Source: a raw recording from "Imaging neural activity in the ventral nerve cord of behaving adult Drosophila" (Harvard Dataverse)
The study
The authors open the dorsal thorax of adult flies and use two-photon imaging to record nerve cord neurons, or axons linking brain and cord, while the fly moves its limbs on an air-supported ball.

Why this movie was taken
It is one whole trial of many, collected to assess the functional properties of DNa01 neurons, a descending pair. Female; split-GAL4 SS00731 drives GCaMP6s (cyan, calcium) and tdTomato (red, activity-independent); white is both. Left: x-z cross-section of the neck connective, 0.208 µm/px horizontally; vertical is depth, scale unknown, spots stretched by optics. Spots are not individually identified, may include other axons, and the fly's left/right is unrecorded. Right: simultaneous infrared side view, one snapshot per frame; computed yellow marks movement during that frame; black where video is missing (it covers 0.8-245.4 s). 300 frames, 0.821 s apart, each the mean of 2 scans, smoothed, without added motion correction. Shared shifts or changes suggest tissue motion. Steps and walking direction are not resolved. No air puff was detected.

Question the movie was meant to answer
Does calcium in DNa01 axons change over time, is it alike in different axons, and does it relate to what the fly is doing?

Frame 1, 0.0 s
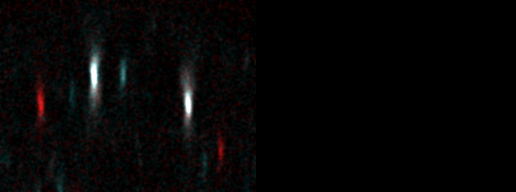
DNa01 is a pair of descending neurons, with cell bodies in the brain and axons running through the neck connective to the ventral nerve cord, where they can influence leg circuits. When such an axon fires, calcium enters through voltage-gated channels and brightens GCaMP6s. This sensor decays over a second or more, so it reports recent bouts of firing rather than single spikes. tdTomato does not respond to activity, so GCaMP6s rising alone argues for calcium, while both markers shifting together argues for tissue motion. In other work, DNa01 has been linked to steering during walking, so the two sides may differ; the trial asks whether they do, and whether their calcium follows movement.

At the start, the connective contains two strong axon profiles carrying both markers, probably the DNa01 pair, though that is a guess. One has a slight GCaMP6s bias, but without a baseline this could reflect expression or calcium. Two outer profiles show almost only tdTomato, so they have either little calcium or little sensor. A weaker profile between the bright pair, and a few fainter ones, show mostly GCaMP6s and may be other axons. The behaviour video has not begun, so activity cannot yet be related to what the fly is doing.

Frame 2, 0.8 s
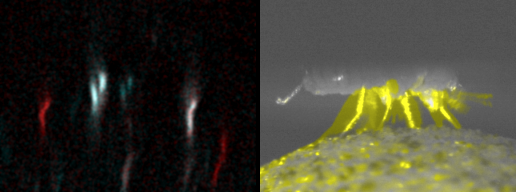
The fly is moving vigorously: movement marks several legs along the body, and the ball's surface is moving too, which fits walking, although steps and direction cannot be read here. The nerve cord and connective are probably being pulled by this effort. The axon profiles all shift and bend together, including the outer pair that carries almost only tdTomato, and one strong profile splits into two. An axon cannot divide in under a second, so this is most likely the same axon caught at two positions while the tissue moved. A deeper profile carrying both markers also appears, probably brought into the imaged plane.

Calcium is harder to judge. The split axon now looks richer in GCaMP6s, while the other strong axon leans slightly toward tdTomato. That could be unequal DNa01 activity during movement, but both were near white saturation before and both are now displaced, so it needs to persist once the tissue settles.

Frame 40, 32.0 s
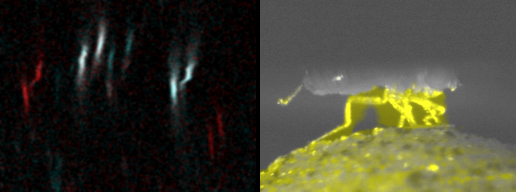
The two strong axons, the presumed DNa01 pair, seem to change their calcium balance separately during nearly continuous movement. The axon beside the weak profile leads until about 5.7 s, then the partner that leaned toward tdTomato at 0.8 s catches up and passes it by 7.4 s. At 16.4 s the partner is clearly the richer in GCaMP6s. Both stay high from then on, and the partner remains the richer on average, by about a tenth, although they draw level at moments such as 21.3 and 27.1 s. At 32.0 s the partner leads again. The first asymmetry therefore did not persist but reversed, which argues against fixed expression alone. Unequal calcium, perhaps linked to steering, is plausible, but the later lead is small and turning is not resolved.

Doubling across the strong, weak and tdTomato-only profiles supports whole-connective motion. The outer pair stays almost free of GCaMP6s throughout, consistent with little sensor.

By 32.0 s several legs are drawn together while one remains extended, and the ball still moves, so behaviour may have changed. No calcium change can yet be tied to this new posture.

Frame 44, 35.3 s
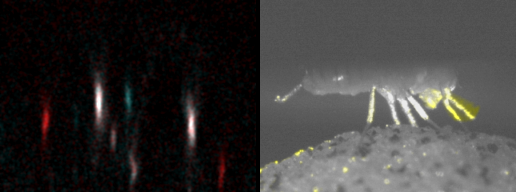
The fly stops driving the ball, and calcium in both presumed DNa01 axons appears to fall. Ball movement weakens by 34.5 s and has nearly ceased by 35.3 s. Most legs are then planted and still, while a pair at one end of the body swings clear of the ball, possibly front legs grooming.

Both strong axons stay white to GCaMP6s-rich until 34.5 s, then lean toward tdTomato at 35.3 s, most clearly in the axon that was GCaMP6s-rich at 32.0 s. A weaker profile between them keeps its GCaMP6s, so this is not a general loss of that signal. The likely reading is less firing as walking ends, with calcium being cleared, so DNa01 may follow walking more than leg movement in general. One late frame and near-saturated cores keep this provisional.

The doubled profiles become single and straight as the fly stops, strengthening the view that doubling came from tissue motion.

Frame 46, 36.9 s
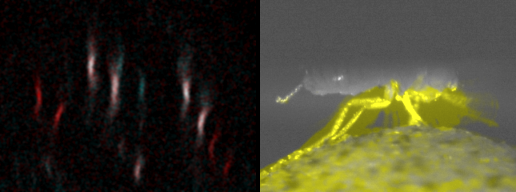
Calcium in both presumed DNa01 axons keeps falling during the pause, and then the fly abruptly drives the ball again. At 36.1 s both axons lean further toward tdTomato, while the weak profile between them keeps its GCaMP6s. This second low frame, with the tissue still settled and both sides alike, strengthens the view that firing dropped when the fly stopped and the sensor is decaying. The legs at one end swing throughout the pause without holding calcium up. Other legs are stirring by 36.1 s while the ball barely turns, but that movement is too recent to test, because GCaMP6s responds slowly.

By 36.9 s the legs sweep widely and the ball moves strongly. Both strong axons, the weak GCaMP6s profile and the tdTomato-only pair appear twice, probably because the two averaged scans caught the connective in different positions. The fall has ended: one axon is level with 36.1 s and its partner is slightly less tdTomato-biased, which could be the start of a calcium rise. Such small, uneven differences amid motion are not yet convincing; GCaMP6s could also lag renewed firing.

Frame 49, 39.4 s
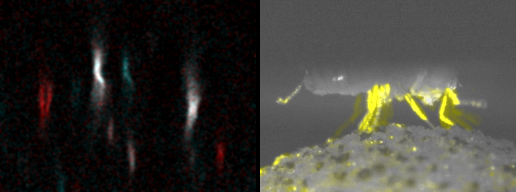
Calcium appears to rise again in both presumed DNa01 axons after the fly resumes driving the ball, which supports the link to walking-like movement. At 37.8 s, with the legs and ball moving strongly, one axon still leans toward tdTomato while its partner is nearly neutral. By 38.6 s both are whiter, and at 39.4 s both are bright, with slight GCaMP6s bias in the axon that was slower to recover. The delay of one to two seconds fits calcium building up and GCaMP6s responding slowly, and the brief inequality could be unequal firing or tissue motion.

The strong profiles have largely merged by 39.4 s, so displacement alone is a weaker explanation. The outer pair remains tdTomato-only and the deeper profiles still lean toward tdTomato, arguing against a general gain in GCaMP6s signal.

At 39.4 s the ball has almost stopped and several legs are drawn together. The persisting signal probably reflects recent firing; if the fly stays stopped, it should decline.

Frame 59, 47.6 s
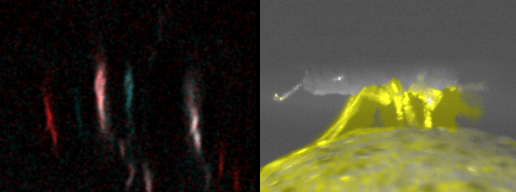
Calcium in both presumed DNa01 axons falls once the fly truly stops, repeating the decline seen at the earlier pause. The fly first moves again: at 41.0 and 41.9 s its legs and the ball are in motion. The axon beside the weak GCaMP6s profile is GCaMP6s-rich at 41.0 s, while its partner leans toward tdTomato. Both form single profiles then, so unequal firing is plausible, though turning remains unresolved.

The ball has almost stopped by 42.7 s and the legs are planted by 43.5 s. Both axons lean toward tdTomato, and more deeply by 45.1 and 46.0 s, when their GCaMP6s relative to tdTomato is about half its value at 43.5 s. This gradual fall, in settled tissue, fits firing dropping while calcium clears and the slow sensor decays. The weak GCaMP6s profile persists, so its signal does not follow this walking-like movement.

At 46.8 s the fly is already driving the ball hard, yet both axons are still at their low, so movement and tissue strain do not raise the signal at once. At 47.6 s the partner axon is whiter, while the other stays tdTomato-biased. DNa01 firing may be resuming unequally, but the connective is displaced again, so this needs to persist.

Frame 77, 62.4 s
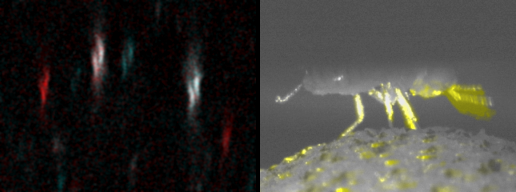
Calcium rises again in both presumed DNa01 axons as the fly keeps moving, but the two sides are not always in step. The partner's lead at 47.6 s does not hold: the axons are level at 48.4 and 49.2 s, and the partner is ahead again at 50.1 s. By 52.5 s both are GCaMP6s-rich. The order then reverses: from 54.2 to 58.3 s the axon beside the weak profile stays richer while its partner is near neutral. Where motion doubles this richer axon, both copies have similar balance, so displacement alone is a poor explanation. Unequal firing is likelier, perhaps related to steering, which cannot be read here.

At 59.9 s, with the ball still moving strongly, the axon beside the weak profile is already falling and the partner takes the lead. The ball slows at 60.7 s, moves again at 61.6 s and is nearly still by 62.4 s, when one end's legs swing clear of it, possibly grooming. Both axons have then lost GCaMP6s, but only the one beside the weak profile leans toward tdTomato. This third decline therefore begins on one side before the stop and spreads to the other around it, as expected if the two axons cut their firing at different times.

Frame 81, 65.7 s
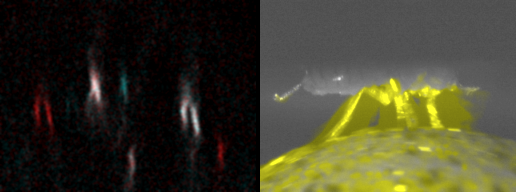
Calcium in both presumed DNa01 axons keeps falling through the short stop, then begins to recover in one of them after the fly drives the ball again. At 63.2 s the ball is still and only the legs at one end move; the axon beside the weak GCaMP6s profile leans further toward tdTomato. Its partner follows by 64.0 s, so the uneven decline at 62.4 s evens out, as expected if firing dropped on both sides and calcium cleared from different starting levels.

The ball is already turning at 64.0 s, yet both axons remain tdTomato-biased through 64.8 s. By 65.7 s the partner is neutral to slightly GCaMP6s-rich in both of its motion-doubled copies, while the other axon stays tdTomato-biased. The similar copies, and an outer profile that doubles but stays tdTomato-only, favour calcium over displacement. The lag fits slow GCaMP6s, so it cannot show whether firing precedes movement. The partner also led at 47.6 s, perhaps through unequal firing.

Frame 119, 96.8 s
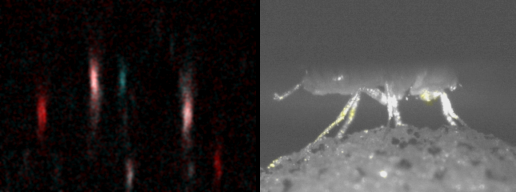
Calcium in both presumed DNa01 axons stays high through a long bout of movement, then falls when the fly comes to rest. Both axons have become GCaMP6s-rich by 70.6 s, so the one that lagged at 65.7 s has caught up. Both remain near white or GCaMP6s-rich to 91.9 s while legs and ball move. Because GCaMP6s decays within seconds, firing was probably renewed repeatedly rather than confined to movement onset. The profiles are mostly single at 86.2 and 91.9 s, so displacement does not explain the high signal.

The partner is slightly richer through most of the bout. From 82.1 to 85.4 s the gap widens, as the axon beside the weak profile dips to about neutral while the partner stays GCaMP6s-rich. Movement continues, so unequal firing is plausible there.

The ball stops at 94.4 s and the legs stay planted with only slight movement. The axon beside the weak profile had already eased from its peak at 91.1 s, but the partner is still GCaMP6s-rich at 94.4 s and declines only afterwards. By 96.8 s both lean clearly toward tdTomato while the weak GCaMP6s profile persists. The main fall thus follows the stop, as expected if firing drops and the slow sensor decays over two to three seconds. This fourth decline shows no obvious leg swinging, so grooming-like movement is not needed for it.

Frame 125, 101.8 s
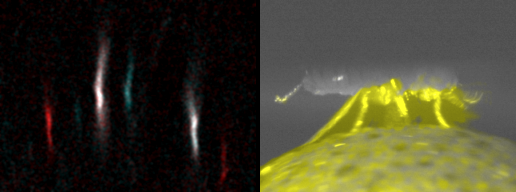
Calcium in both presumed DNa01 axons falls to a low during the rest, then climbs on both sides once the fly moves vigorously again. Through 97.7 and 98.5 s the legs stay planted and the ball is still, while both axons lean further toward tdTomato, as expected if firing stays low and calcium clears. A brief movement beneath one end of the body at 97.7 s, possibly proboscis extension, brings no calcium rise, so not every movement engages these axons.

By 99.3 s legs and ball are moving hard, yet both axons remain tdTomato-biased. They pale at 100.1 s, whiten at 101.0 s and are nearly neutral by 101.8 s, with the partner slightly ahead. The motion-doubled copies change together, the final profiles are single, and the outer pair stays tdTomato-only, favouring calcium over displacement. This recovery is more even than those at 47.6 and 65.7 s, so onset need not be strongly lopsided. The lag of about a second fits slow GCaMP6s and does not show whether firing precedes movement.

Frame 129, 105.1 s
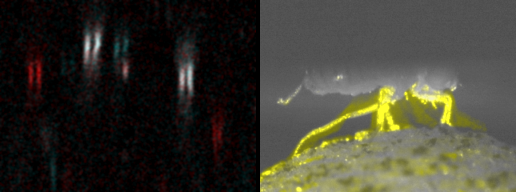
Calcium in both presumed DNa01 axons finishes recovering and stays up while the fly keeps moving, although its drive on the ball weakens. The axons pass from nearly neutral to slightly GCaMP6s-rich by 102.6 s and are clearly so at 104.2 s, when the partner is the richer. That imbalance is modest and does not hold cleanly: at 105.1 s both axons are white to slightly GCaMP6s-rich, and the partner's two motion copies differ, so unequal firing is unproven.

After 101.8 s the ball moves less, yet the legs still sweep and reach across it. Persisting calcium could mean continued firing during slower movement, or slow GCaMP6s decay after the vigorous start; the next second or two should help separate these.

The connective is displaced repeatedly. A tdTomato-leaning profile appears below the weak GCaMP6s one at 102.6 and 105.1 s, probably another axon brought into the imaged plane rather than a calcium change.

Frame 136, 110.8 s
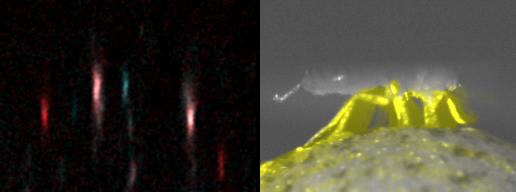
Calcium in the presumed DNa01 axons becomes unequal during the end of the bout, then falls on both sides as the fly rests. At 105.9 s, with legs and ball moving, both axons lean slightly toward tdTomato. By 106.7 s the partner is white to GCaMP6s-rich while the axon beside the weak profile stays tdTomato-biased. Each axon's two motion copies broadly agree, so unequal firing is plausible, perhaps related to steering. The fly kept moving vigorously, so the hoped-for test of slower movement never came.

By 108.3 s the legs are planted and the ball is still. Both axons then lean progressively toward tdTomato through 110.0 s, while the weak profile keeps its GCaMP6s. This fifth decline around a stop fits calcium clearing after firing drops. Movement beneath one end of the body, possibly the proboscis, again brings no rise.

At 110.8 s the fly drives the ball hard, but both axons remain tdTomato-biased, with the partner perhaps paling slightly, consistent with the usual onset lag.

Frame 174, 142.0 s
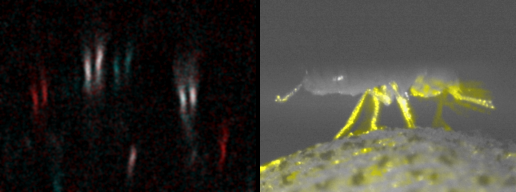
Calcium in the two presumed DNa01 axons diverges, giving the clearest sign yet that they can be active unequally. Both have recovered by 114.1 s. When the ball briefly stops at 115.7 s both ease to near neutral, then rise again as it moves, and both are high at 121.5 s. From 123.9 to 131.3 s, through almost continuous movement, the axon beside the weak profile stays GCaMP6s-rich while its partner leans toward tdTomato; at 128.0 s the difference is nearly twofold. By 132.1 s the order has reversed. Single profiles, and matching motion copies where they double, show the same split, so displacement or fixed expression explains this poorly. Alternating firing is likelier, perhaps with turning, which is unresolved.

The fly stops at 136.3 s with the partner high, and both axons then fall in settled tissue. The high partner signal at 137.1 s with planted legs is therefore calcium not yet cleared, within a second or so of the stop. The partner falls more slowly than at 94.4 s and is still about twice as rich as the other axon at 139.5 s, so it may have kept some firing during this pause.

The ball moves again by 140.4 s, and at 142.0 s one end's legs swing clear while it moves modestly. Both axons have recovered to near neutral, and neither clearly leads.

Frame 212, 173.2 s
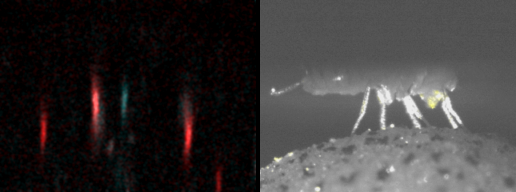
Calcium in both presumed DNa01 axons falls and then stays low through a long rest, the most sustained quiet period so far. The ball is still by 142.8 s, although one end's legs go on swinging until about 143.6 s; calcium falls on both sides regardless. By 146.9 s the legs are planted and both axons lean clearly toward tdTomato. The axon beside the weak profile levels off near 152 s, at about a quarter of its usual GCaMP6s during movement. The partner keeps sinking until about 160 s, to roughly an eighth, and both then stay flat to 173.2 s. The fall fits calcium clearing after firing drops, and the long floor suggests little firing at rest. The unequal floors may reflect different sensor levels or weak remaining activity on one side. The weak profile keeps its GCaMP6s throughout.

Movement beneath one end of the body, probably the proboscis, recurs without a calcium rise. The connective still shifts: profiles smear at 157.6 and 162.5 s and double at 168.3 s. These shifts tend to follow the movement beneath the body, so feeding-like movements probably pull the cord. Doubling therefore does not require walking, and tissue motion alone does not mimic the GCaMP6s rise, strengthening the case that the rises during walking-like bouts are calcium.

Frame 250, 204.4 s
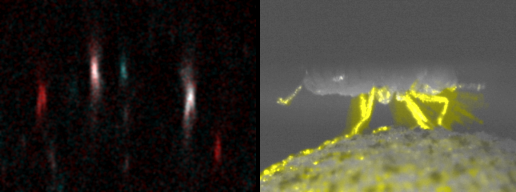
Calcium climbs in one presumed DNa01 axon while the fly is still at rest, well before it moves. From about 180 s the axon beside the weak profile rises slowly and then faster, and by 197.0 s its GCaMP6s relative to tdTomato is about two and a half times its value at 173.2 s. Its partner stays at its floor, and the legs hold the same planted stance with the ball still. The rising axon's tdTomato is steady, and the partner and the outer pair do not follow, so this is poorly explained by depth, motion or a general signal change. It probably reflects one-sided firing that builds during rest. In the related steering neuron DNa02, lateralized odour still changes firing in a fly that is standing still, read as a latent steering drive (PMC12279373); a similar drive is possible here, but no stimulus is reported. The weak GCaMP6s profile dims by about half from 194 to 198 s, so it is not perfectly constant.

The fly moves briefly at 197.8 s, and only then does the partner begin to rise, reaching about half its usual active level by 199.4 s. The fly is planted again from 199.4 to 201.9 s, while the first axon declines and the partner holds. When movement resumes at 202.7 s the partner takes the lead, and at 204.4 s it is near neutral while the other is tdTomato-biased. Calcium in these axons can therefore precede movement, and one side can be active alone.

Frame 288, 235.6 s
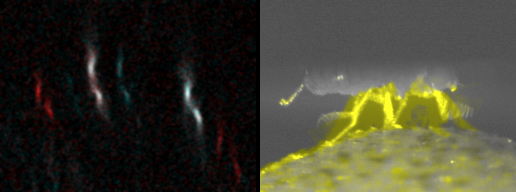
Both presumed DNa01 axons are active through this bout of movement, but calcium swings from one side to the other, supporting separate control of the pair. The partner leads first: at 205.2 and 206.0 s it is near neutral while the axon beside the weak profile is clearly tdTomato-biased. That axon then catches up, and by 209.3 s both are white or slightly GCaMP6s-rich. It takes the lead for about ten seconds, from 210.1 to 220.8 s, and most strongly at 220.0 s, when its partner leans toward tdTomato. Both are single profiles at 220.0 s, as in the similar split at 126.4 s, so displacement explains this poorly.

The sides are level and both GCaMP6s-rich from 221.6 to 224.9 s. The order has reversed by 226.5 s, and the partner stays ahead to 235.6 s, when both of its motion copies are GCaMP6s-rich and both copies of the other are slightly tdTomato-biased. Legs move throughout, so movement alone does not determine which side leads. Each lead lasts seconds, longer than a step, which suits a slow drive such as sustained turning, but turning is unresolved. The outer pair stays tdTomato-only, arguing against a general signal change.

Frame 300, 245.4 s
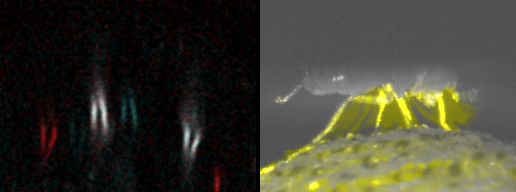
Calcium in both presumed DNa01 axons falls during a short stop and returns as the fly moves again, repeating the trial's main pattern. The partner's lead fades after 237.2 s: by 238.8 s the ball is nearly still, and both axons remain white. They lean toward tdTomato only by 240.5 s, in settled single profiles, with the legs planted. Here the visible decline follows the stop, as expected if firing drops and slow GCaMP6s decays, although the exact firing time is hidden.

At 242.1 s the legs sweep and the ball has begun to move, yet both axons lean further toward tdTomato in both motion copies. By 243.8 s the partner is GCaMP6s-rich while the other is near neutral; by 245.4 s both are white to slightly GCaMP6s-rich. The partner also led at 47.6 and 65.7 s, but whether this reflects steering remains unresolved. The weak profile keeps its GCaMP6s and the outer pair stays tdTomato-only, so shared rises and separate imbalances probably both reflect DNa01 calcium.

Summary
DNa01 neurons carry commands from brain to nerve cord; firing admits calcium, which GCaMP6s reports with a lag of about one to two seconds, while tdTomato provides an activity-independent reference. Two strong axon profiles, presumed to be the DNa01 pair, showed high calcium during bouts of leg and ball movement and low calcium at rest. Calcium fell around stops at 35.3-36.1, 43.5-46.0, 62.4-64.0, 94.4-98.5, 107.5-110.0, 136.3-139.5 and 238.9-241.3 s, usually over two to three seconds, and recovered after movement resumed, for example by 39.4, 101.8 and 245.4 s. In the long rest from 142.8 s it sank to about a quarter of its moving level in one axon and an eighth in the other. The side beside the weak profile then climbed alone from about 180 s, well before the fly moved at 197.8 s. Within bouts the two sides diverged and swapped the lead, at 123.9-131.3 versus 132.1-140.4 s and 210.1-220.8 versus 226.5-235.6 s. The connective shifted and doubled with the fly's efforts, but the outer profiles stayed tdTomato-only, so motion alone does not explain these changes.

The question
Largely answered for the presumed pair. Calcium clearly changes over time, being several times higher in movement than in the long rest. The axons share most of this change, but they are not always alike: one can lead for ten seconds while the fly moves, or rise alone while it rests. Calcium follows ball-driving, trailing it by about one to two seconds, and falls while one end's legs swing with the ball still (62.4-63.2, 142.8-143.6 s). High calcium with planted legs at 137.1 s is signal not yet cleared after the stop at 136.3 s. The true mismatch is the one-sided rise before 197.8 s. Another trial from this fly shows the same movement-rest difference and similar swaps between sides. Axon identity remains presumed, because the SS00731 line also labels some ascending neurons and occasionally two descending neurons per side (PMC12279373). Turning was not resolved, so a link to steering is not shown here.

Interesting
First, the lead alternates between sides over seconds within moving bouts. In other work the right-left difference in DNa01 firing relates to turning velocity (PMC12279373), so this could mean alternating turns. Confidence is high that the sides differ and moderate for the turning link. Aligning GCaMP6s/tdTomato ratios to ball rotation would test it.

Second, one axon's calcium builds for well over ten seconds in a resting fly and reaches two and a half times its floor before movement begins. It could be a growing one-sided drive that stays below the threshold for walking, as suggested by the related DNa02 neuron's responses in standing flies (PMC12279373), or activity unrelated to the coming bout. Other starts, at 46.8, 99.3 and 110.8 s, show no such build-up. Confidence is high for the rise and low for its meaning, since it is one event. Many long rests, and driving one DNa01 neuron weakly at rest, would test it.

Third, grooming-like leg swings (62.4-63.2, 142.8-143.6 s) and proboscis-like movement (97.7, 188.8 s) bring no clear calcium rise that follows them. DNa01 may be recruited for locomotion rather than any movement. Confidence is moderate, but low for the behaviours' identity. Scored grooming and sugar-induced proboscis extension would test this.

Fourth, the weak GCaMP6s profile is alike in movement and rest, apart from dimming by about half from 194 to 198 s. It could be an off-target axon with steady calcium, or one with little tdTomato and high baseline sensor. Confidence is low. Tracing single labelled cells and silencing them would separate these.

